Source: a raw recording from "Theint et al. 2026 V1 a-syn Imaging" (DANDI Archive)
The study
The authors inject alpha-synuclein pre-formed fibrils, which seed aggregates like those of Lewy body dementias, or a control solution into primary visual cortex (V1) of Thy1-jRGECO1a mice, then image the awake animals through a cranial window over the following months, at rest and while they view gratings.

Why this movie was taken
It is one of many recordings collected to compare neuronal activity between treatments and over time. It shows upper layers of V1 in an awake, head-fixed mouse facing a black screen, 3 months after injection; no grating is shown. The file does not say which injection this mouse received. Left: jRGECO1a fluorescence, a red calcium indicator that brightens in neurons and their processes when they fire; it does not report aggregates. Right: same field, dF/F against each pixel's 30th percentile in this clip, 0% black to +80% white; faint flickering grain is photon noise. Pixels 1.1 µm. Excerpt of 59.6 s, 150 frames, each averaging 4 raw frames taken at 10 Hz (about 0.4 s per frame), so faster events are blurred. Frames are rigidly aligned; motion in depth remains, bleaching is uncorrected, and the picture may be rotated or mirrored.

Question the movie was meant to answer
Which neurons are active without a visual stimulus, how often, and do they fire together or separately?

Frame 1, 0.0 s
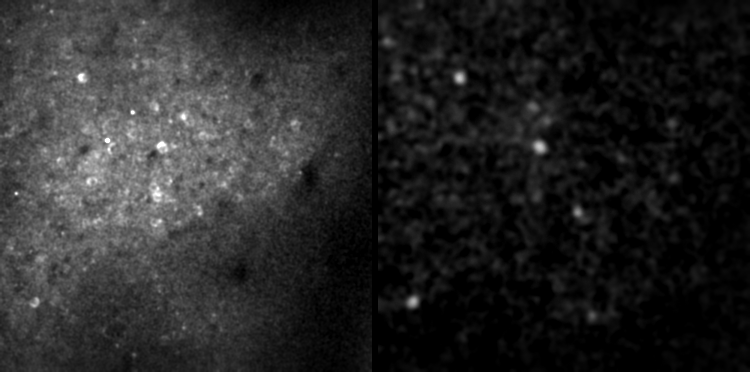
The upper layers of V1 are a dense network of excitatory pyramidal neurons, kept in check by local interneurons and embedded in a felt of dendrites and axons. In Thy1 lines the indicator is carried mainly by pyramidal cells. When such a cell spikes, voltage-gated channels admit calcium, jRGECO1a binds it and brightens, and the signal fades as calcium is pumped out. In V1 of anaesthetised Thy1-jRGECO1a mice it halves in only about 0.11 to 0.18 s [PMC6181368], so a single brief flash can be largely gone by the next frame, while a signal held over several frames suggests continued spiking. In an awake mouse facing a black screen, firing must come from recurrent input, thalamus and brain state such as arousal or movement, rather than a grating. The recording asks whether that firing is sparse or shared; alpha-synuclein seeding might alter it, but this mouse's treatment is unknown.

At the start, the network is sparsely active. About four cell bodies stand well above baseline, widely separated, with a few weaker ones, while many other visible somata stay near theirs. Some somata appear as rings because the indicator is largely kept out of the nucleus. Faint streaks near the central active cell may be its dendrites. The neuropil shows no broad rise, which argues against a population-wide event now. These cells probably fired just before or during this frame; whether they are linked needs later frames.

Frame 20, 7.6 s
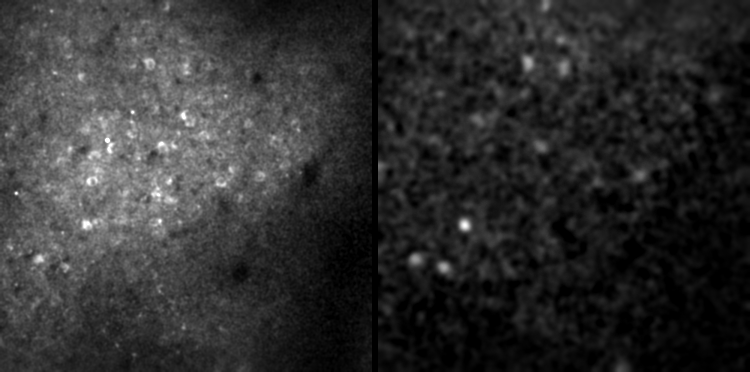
The network keeps its activity sparse by passing firing from one small, changing set of pyramidal cells to another, but twice it also rises more broadly. The four cells bright at the start are back near baseline by 1.2 s, as expected for brief spiking followed by calcium clearance. Meanwhile a far neuron flashes very strongly at 0.4 s and has halved by 0.8 s. After a dip at 2.0 s, a central neuron flashes at 2.4 s, probably in a burst, and by 2.8 s it is joined by at least two others as strong. About ten cells are then up and the neuropil climbs about 12% above its usual level, so these cells probably share some drive. At 4.8 s one neuron dominates over a similar neuropil rise. Activity then drops to almost nothing at 5.2 s and recovers by 6.4 s with several cells up at once.

Now three nearby somata are active together, and a cell seen at 1.2 s fires again, probably with the same neighbour. Such repeats hint at shared input, but two coincidences could be chance. The central cell from the start is weakly raised again, while the neuropil is only slightly up.

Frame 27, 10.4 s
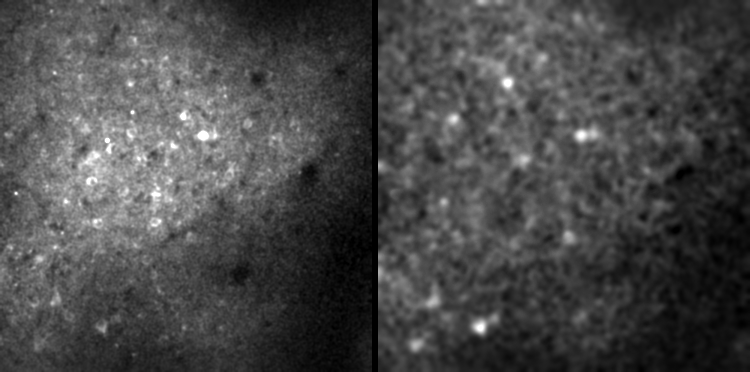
The network moves from scattered, one-by-one firing to its strongest shared rise so far. The three neighbours that were up together are mostly back near baseline by 8.0 s, so their coincidence was short. Different somata then take brief turns. One neuron on the far side of the field, weakly raised beside a neighbour at 8.0 s, probably fires again and much more strongly by 9.6 s, with a trace left at 10.0 s, when almost every other cell is quiet.

At 10.4 s about twelve widely spaced somata are up in the same frame, including a close pair and a cluster far from it, and the neuropil between them brightens to about 20% above its usual level, clearly more than at 2.8 and 4.8 s. Because the neuropil pools many dendrites and axons, this suggests a shared barrage, perhaps recurrent drive or an arousal or movement signal. Yet most visible somata do not flash, so firing is still sparse. The dark patch near the vessel is the vessel itself, which carries no indicator and so stays dark while the tissue around it brightens. Cell outlines keep their places and contrast, so the rise is probably mostly neuronal, though a small shift in depth cannot be excluded.

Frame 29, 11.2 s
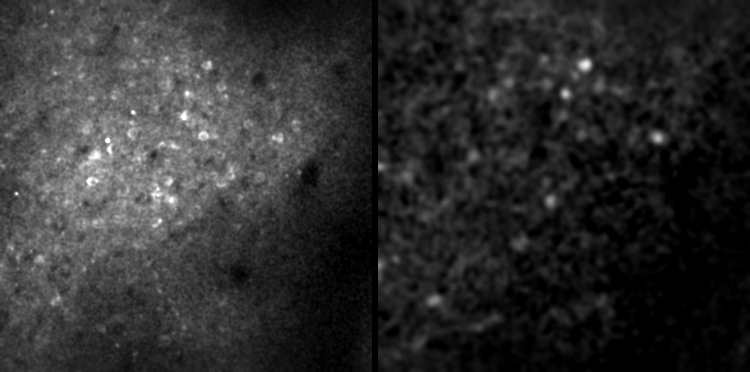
The shared rise is brief, and the network returns to firing from a changing set of scattered cells. The neuropil brightening has weakened by 10.8 s and is close to its usual level by 11.2 s, as expected when a short barrage ends and calcium is quickly cleared. Cell outlines keep their contrast through the fall, so loss of focus is an unlikely cause.

The somata do not fade together. Of the close pair, the stronger cell is only weakly raised by 10.8 s, while two other cells active at 10.4 s stay up through 10.8 s before fading, perhaps because they spiked longer. Two neighbouring somata join at 10.8 s, along with an angular cell with a short process and a curved streak that may be a dendrite. At 11.2 s these have faded and different, widely spaced neurons are up, including two near each other. One cell from the 10.4 s group is up again after dimming, a possible repeat. Any shared drive thus seems to have recruited few neurons, with staggered timing.

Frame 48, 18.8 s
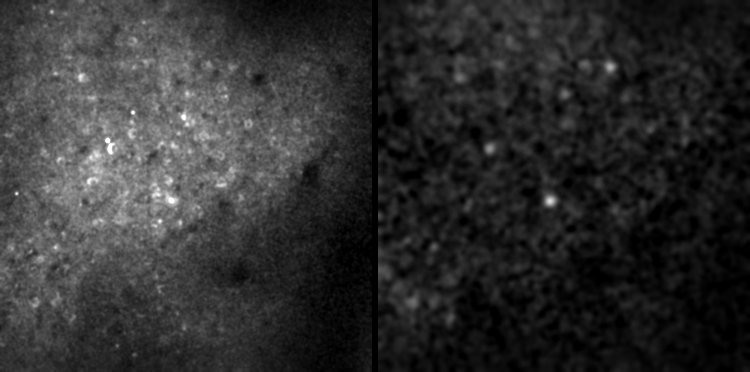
The network keeps firing sparsely, but some of the same pyramidal cells now return together. By 12.0 s a few new cells flash strongly, and they too soon fade. At 13.2 to 13.6 s a neuron at the edge of the field, a central neuron and a third between them rise within a frame of each other. They are down or weak at 15.2 s, when a different neuron dominates, and all three are up again at 16.0 to 16.4 s. The central neuron fires once more from 18.4 s and is still up at 18.8 s beside a faint third cell, without the edge cell. Several neurons from 11.2 s also recur: one is up at 17.2 s and nearly alone at 17.6 s, others at 18.8 s.

Shared or recurrent input could recruit such a loose ensemble, though frequently active cells can overlap by chance. Network-wide drive does not explain the grouping: the neuropil is at its usual level when the trio is up, whereas at 17.2 s it rises about 11% with only one soma clearly strong. That rise is followed by a quiet dip at 18.0 s, when one low-lying pair of cells is almost alone.

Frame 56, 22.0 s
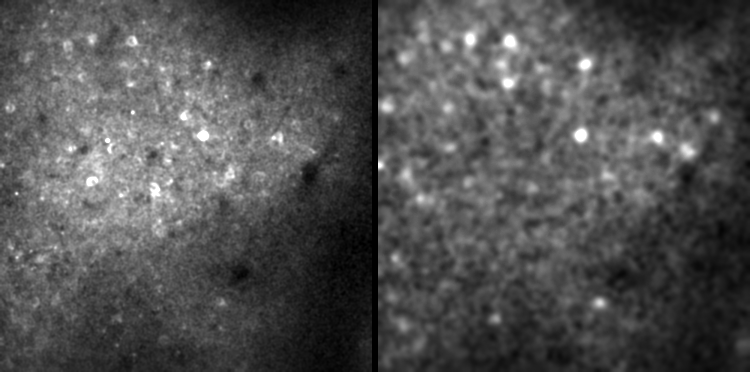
The network swings from nearly solitary firing to its strongest shared rise so far. At 19.2 s the third member of the recurring trio dominates while almost every other cell is quiet, and it holds its signal through 19.6 s, so it probably keeps spiking. By 20.0 s its calcium is clearing, and a close neighbour and a more central cell are weakly up. After a slight, diffuse rise at 20.4 s, the network is almost silent at 20.8 s.

At 22.0 s about a dozen widely spaced somata are strongly raised, and nineteen of 99 neurons followed are active, more than independent firing would produce. The neuropil brightens about 27% across most of the field. Several of these cells were already faintly up at 21.6 s, so recruitment began earlier. This fits a shared barrage, perhaps from arousal, movement or recurrent input. Cell outlines keep their places and contrast, and small, steady bright puncta do not brighten in step, so neither a focus change nor a general brightening explains most of it. The crescent that seems to dim is the bright cytoplasm of the central neuron, which simply does not join in. Many visible somata still show no strong flash.

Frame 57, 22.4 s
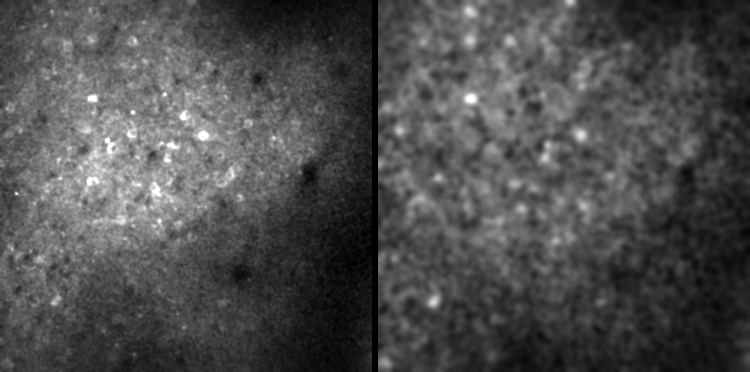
The somata begin to fall silent while the neuropil stays up, and firing passes partly to other pyramidal cells. The somata strongly raised at 22.0 s keep on average about 40% of their signal 0.4 s later. The central neuron is the clearest of them, and a neighbouring pair a weaker trace. One soma that was quiet a moment ago now dominates, probably a short burst, and a few scattered cells, including a small central pair, are weakly to moderately up. Neuropil is still about 25% above its usual level, almost as high as at 22.0 s, so dendrites and axons outlast the somatic peak and some network-wide drive probably continues.

The somatic fall needs no special cause. jRGECO1a in V1 of Thy1 mice halves in under 0.2 s [PMC6181368], and other flashes in this clip lose about as much in one frame. It suggests that most cells spiked only briefly during the barrage. The crescent that brightens is the central neuron of the earlier trio, which probably fires weakly now.

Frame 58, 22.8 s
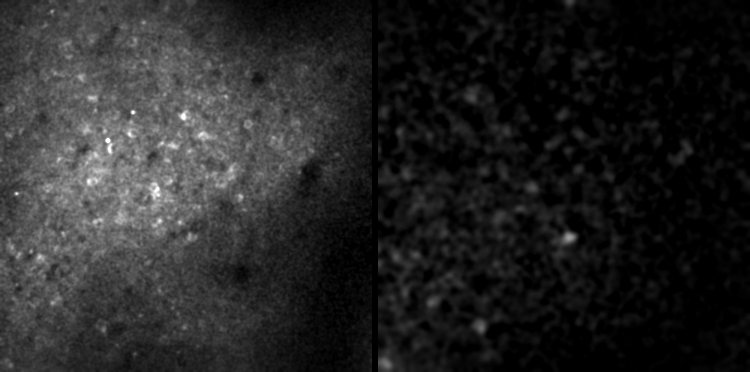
The network drops to near silence, and its broad neuropil signal goes with the somata. The neuron that dominated at 22.4 s has fallen almost to baseline, the central neuron and the small pair are no longer clearly raised, and neuropil is back at its usual level across the field. Only one soma, which was not clearly active a moment ago, stands out moderately, with a weaker one far from it, so any firing now is confined to very few cells.

A withdrawal of shared drive, perhaps with inhibition following the barrage, could quiet the network. The speed fits: with a half-time under 0.2 s in Thy1 mice [PMC6181368], most calcium signal can clear in 0.4 s once spiking stops. Cell outlines keep their places and contrast as the signal falls, so movement out of focus is not needed to explain it, although a small shift cannot be excluded. What ended the drive is not visible here, because the movie reports neither inhibition nor the animal's behaviour.

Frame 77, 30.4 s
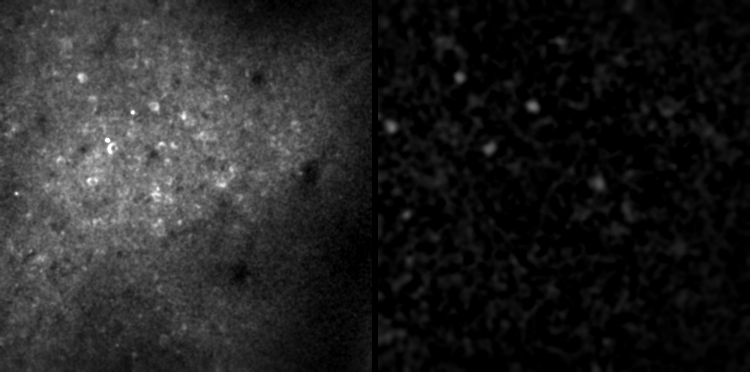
The network passes through a quiet spell into another shared rise, then leaves the recurring trio active together. From 23.2 to 24.8 s almost no soma is active and the neuropil stays about 15% below its usual level, the longest lull so far, straight after the biggest barrage. Steady bright puncta dim less than the neuropil over this spell, so the lull is probably a real drop in calcium, as withdrawn drive or inhibition would produce, though neither is measured.

At 25.6 s scattered somata return, and at 26.0 s the trio's third cell flashes strongly together with a central neuron that was bright with it at 0.0 s. At 28.0 s two others flash very strongly, with several weaker cells and broad neuropil, which fits renewed shared drive; a second, partly different set follows at 28.8 s. The trio's edge cell is up from 29.2 s, its third cell dominates at 29.6 to 30.0 s, and its central neuron, seen as a bright crescent of cytoplasm, joins at 30.0 s. All three are still weakly up at 30.4 s with the neuropil low. This third coincidence after 13.6 and 16.4 s supports a loose ensemble.

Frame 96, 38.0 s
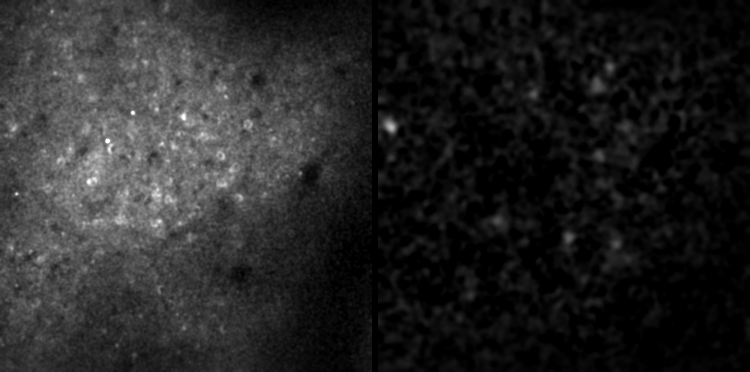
The network keeps firing sparsely, and the trio active at 30.4 s breaks up: its members fire again at different times. The third cell is the strongest at 31.6 s, is weak at 32.8 s and rises again at 34.0 to 34.4 s, so it probably spikes repeatedly. The edge cell is the strongest at 38.0 s, when only weak cells accompany it. So membership is loose: these cells coincide now and then but also fire alone.

A different neuron, weakly up at 30.4 s, dominates at 35.2 to 35.6 s as part of a burst of about six separated somata. Several of them stay up through 36.0 s, longer than the indicator takes to clear after one brief burst, so they probably keep spiking for about a second. Throughout, the neuropil stays within a few percent of its usual level, apart from a dip near 31 s, so this somatic burst comes without a broad barrage. A central neuron also strengthens again at 34.4 s, when the trio's third cell is up, as it did at 0.0 and 26.0 s, and has faded by 35.6 s.

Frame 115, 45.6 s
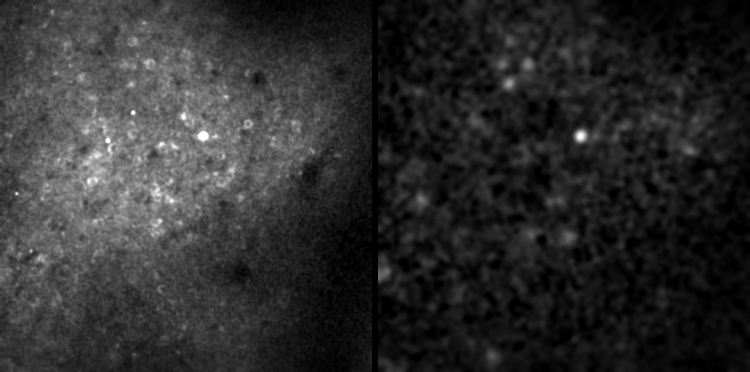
The network keeps handing strong firing from one pyramidal cell to another, with one broader rise between. At 39.2 s several scattered somata are modestly raised. At 40.0 to 40.4 s the neuron that dominated at 35.6 s flashes very strongly again and several others are up, including the edge cell from 38.0 s and a close neighbour, while the neuropil stays at its usual level. Such selective somatic rises fit spiking. At 41.6 s somata and neuropil are low, another short lull.

At 42.4 s about ten cells are up together and the neuropil rises about 7%, a moderate shared rise that has largely faded by 43.2 s; one of the 40.4 s cells lies among those still up then. At 44.4 s a central neuron and the trio's third cell flash strongly together, as they did at 0.0 and 26.0 s, so this pair recurs more often than independent timing would predict. Both have faded by 45.6 s. Another neuron then dominates, while three neighbouring somata rise together weakly, hinting at shared local input. Neuropil is again slightly raised, but few somata fire strongly, so broad drive barely synchronizes output.

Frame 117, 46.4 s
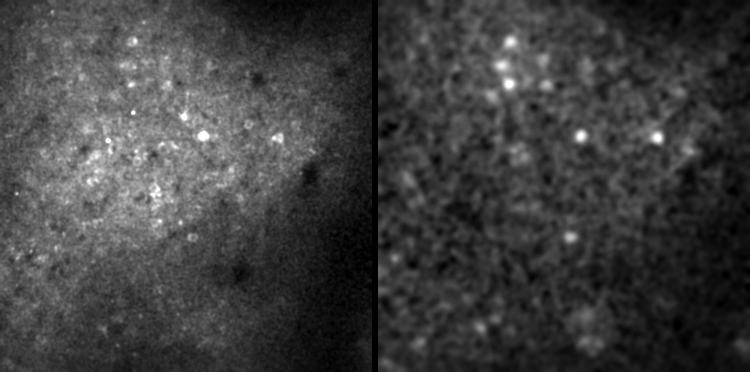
The network shifts from one dominant neuron to a more shared rise, and it recruits many of the same pyramidal cells as the barrage at 22.0 s. The neuron that dominated at 45.6 s stays strongly raised through 46.4 s, which suggests continued spiking rather than a single spike. A distant soma that was faint at first peaks at 46.0 s and is dimming by 46.4 s, so recruitment is staggered.

The three weakly raised neighbours split: two strengthen by 46.4 s while the third fades. A nearby cell, only faint at 45.6 s, joins them strongly. Another soma, on the far side of the dominant cell, goes from near baseline to strongly raised within one frame, probably a burst. The dominant cell, this far soma and the local group were all up at 22.0 s: eight of the eleven active neurons are shared, where about three would be expected by chance. This supports a recurring ensemble, probably wired together or driven by the same input.

Neuropil brightens about 15% in step, fitting a shared barrage. Cell outlines keep their contrast, so a focus change is unlikely to explain the coactivation. Most somata still do not flash.

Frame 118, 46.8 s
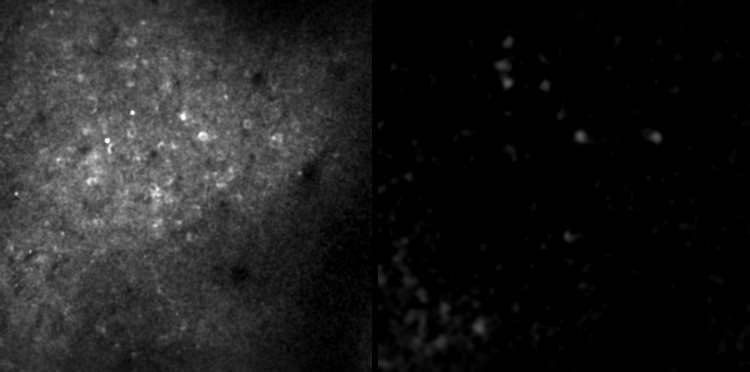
The same pyramidal cells that were active a moment ago keep their calcium while almost everything around them falls below baseline. The dominant neuron, the soma beyond it that rose so suddenly, the fainter distant soma and the local group all remain dimly raised, at roughly half their earlier signal over the surrounding neuropil, whereas the weaker neighbours have mostly gone. Residual calcium after spiking would persist like this, so these cells' rises at 46.4 s were probably real, which strengthens the case for local coactivation.

The neuropil drops from about 15% above to about 9% below its usual level within 0.4 s, and stays slightly raised only in one corner of the field. The shared drive has probably ended, as after 22.0 s, perhaps with inhibition taking over, though the movie reports neither. The inactive cell outlines stay in place and as clear as usual, so a jolt or tilt of the tissue is not needed to explain the fall; a small shift in depth cannot be excluded.

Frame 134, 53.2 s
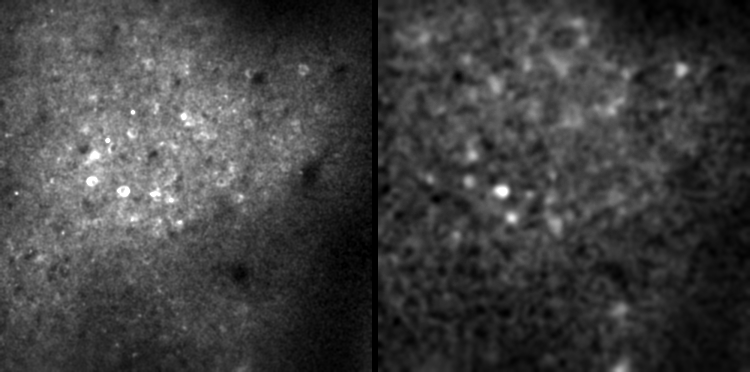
The network passes firing to new pyramidal cells, almost falls silent, then makes another broad rise. The local group and dominant neuron of 46.8 s are down by 48.0 s, when about seven separated somata, several near one edge of the field, are up, again including the trio's third cell with its central partner. At 48.4 s a far cell near the vessel flashes strongly; it and several others are still dimly raised at 48.8 s, as residual calcium or further spiking would leave them. By 50.0 s a different pair dominates.

At 51.2 and 52.0 s nearly everything lies below baseline, with the neuropil 15 to 19% low while steady bright puncta hold their level, so this is probably a real lull. Two somata still stand out at 52.0 s, so such lulls are not complete silence.

At 53.2 s one neuron dominates with a close neighbour and several weaker cells, including probably one of the 50.0 s pair. The neuropil rises about 17%, less than at 10.4 and 22.0 s, which could reflect arousal or recurrent drive. None of the cells active now was active at 22.0 or 46.4 s, so similar broad drive can recruit a different set. Strong firing still stays confined to few cells.

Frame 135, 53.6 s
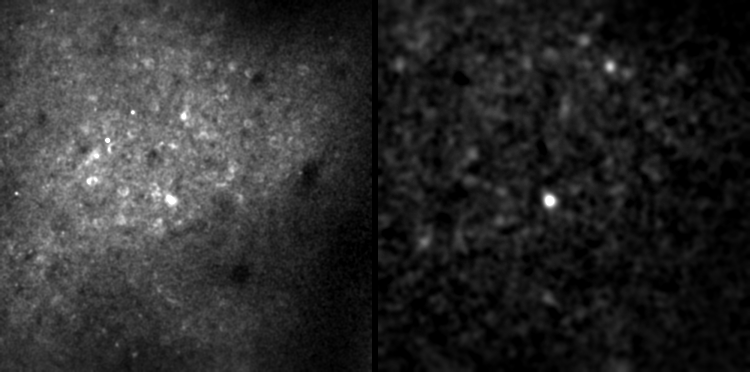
The network hands strong firing from one pyramidal cell to another within one frame, and the broad neuropil rise ends. A soma a short way from the previous dominant neuron, only faintly raised at 53.2 s, now far exceeds every other cell, probably a short burst. One distant soma is moderately up, while the remaining cells are weak. With the neuropil only slightly above its usual level, a general brightening cannot explain such a selective flash.

The previous dominant neuron keeps only a faint trace, its close neighbour is nearly at baseline, and two other cells from 53.2 s stay dimly raised. These traces fit residual calcium, so that activity was probably real. The cells strong at 53.2 s keep on average about 30% of their signal, which ordinary clearance allows: jRGECO1a in Thy1 mice halves in under 0.2 s [PMC6181368]. Cell outlines keep their contrast, so the rise probably ended because shared drive was withdrawn and most cells had spiked only briefly.

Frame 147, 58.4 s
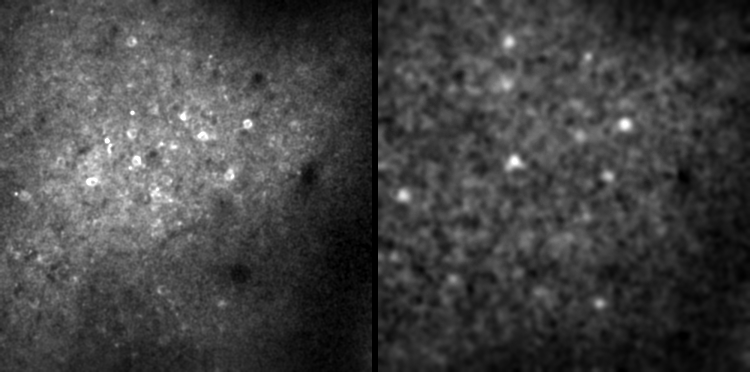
The network falls mostly below baseline, then recovers unevenly into another shared rise, with strong firing still confined to few pyramidal cells. By 54.4 s the dominant neuron is no longer raised, as calcium clearance would produce. One distant soma stands out while nearly everything else is low, so again the lull is not complete silence.

Two nearby somata appear faintly at 56.0 s. They belong to the local group that fired at 22.0 and 46.4 s. Their signals rise and fall several times through 58.4 s, not always together, so they probably spike repeatedly under partly shared input; a slow focus drift would not make them fluctuate like this. Another cell, weak at 56.8 s, strengthens to become the brightest at 58.0 s. By 58.4 s an angular central soma and two distant ones are strongly raised, having been near baseline at 57.6 s, so recruitment is staggered.

Neuropil fluctuates, dipping at 57.2 s, before jumping to about 18% above its usual level at 58.4 s, as arousal or recurrent drive might produce. Six of the eleven cells now active were also active at 22.0 s, about twice the chance number, so part of that ensemble returns. The dark patch beside the vessel is the vessel lumen, which cannot brighten.

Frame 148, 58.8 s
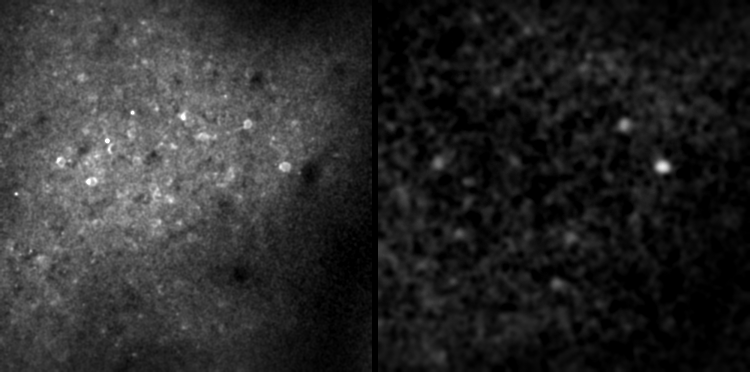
The network's shared rise ends within one frame, leaving strong signal in one pyramidal cell beside the vessel that was near baseline at 58.4 s. This is probably a short burst: the same cell flashed strongly at 48.4 s, and the neuropil, back at its usual level, rules out general brightening. One strong soma from 58.4 s keeps a reduced signal, consistent with residual calcium. The angular central cell keeps only a faint trace, most others are near baseline, and a few different somata are weakly up.

The cells strong at 58.4 s keep on average about 30% of their signal. That is ordinary clearance for jRGECO1a in Thy1 mice, which halves in under 0.2 s [PMC6181368], so most of these cells spiked briefly and then stopped. Inactive cell outlines stay in place and about as clear as usual, so a shift in depth is not needed to explain either the fall or the handover to the new cell. The local pair falls with the rest, which suggests that its repeated spiking ended when the shared drive did.

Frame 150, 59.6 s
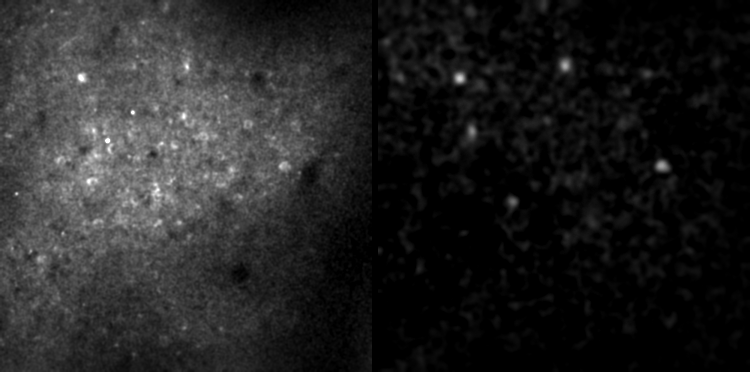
The network ends the clip as it began, with a few scattered pyramidal cells taking turns. The cell beside the vessel strengthens to 59.2 s, when it is nearly alone, and remains raised but dimmer at 59.6 s. This rise over two frames and partial decay fits a burst followed by calcium clearance. A moderately raised neighbour fades over the same interval.

Four other somata stand out at 59.6 s. The trio's third cell was faintly up at 59.2 s and the rest were near baseline, so recruitment is slightly staggered. One has a short tail, possibly a proximal dendrite. The neuropil is near or slightly below its usual level, so general brightening cannot explain these rises.

Over the minute, strong firing was sparse: typically about four of 99 neurons followed were active in a frame. But the neurons were not independent. Their active numbers rose together more often than independent firing would produce, and the barrages at 22.0, 46.4 and partly 58.4 s drew on many of the same cells. Stable cell outlines and steady puncta make tissue movement an unlikely main cause, though small shifts in depth cannot be ruled out.

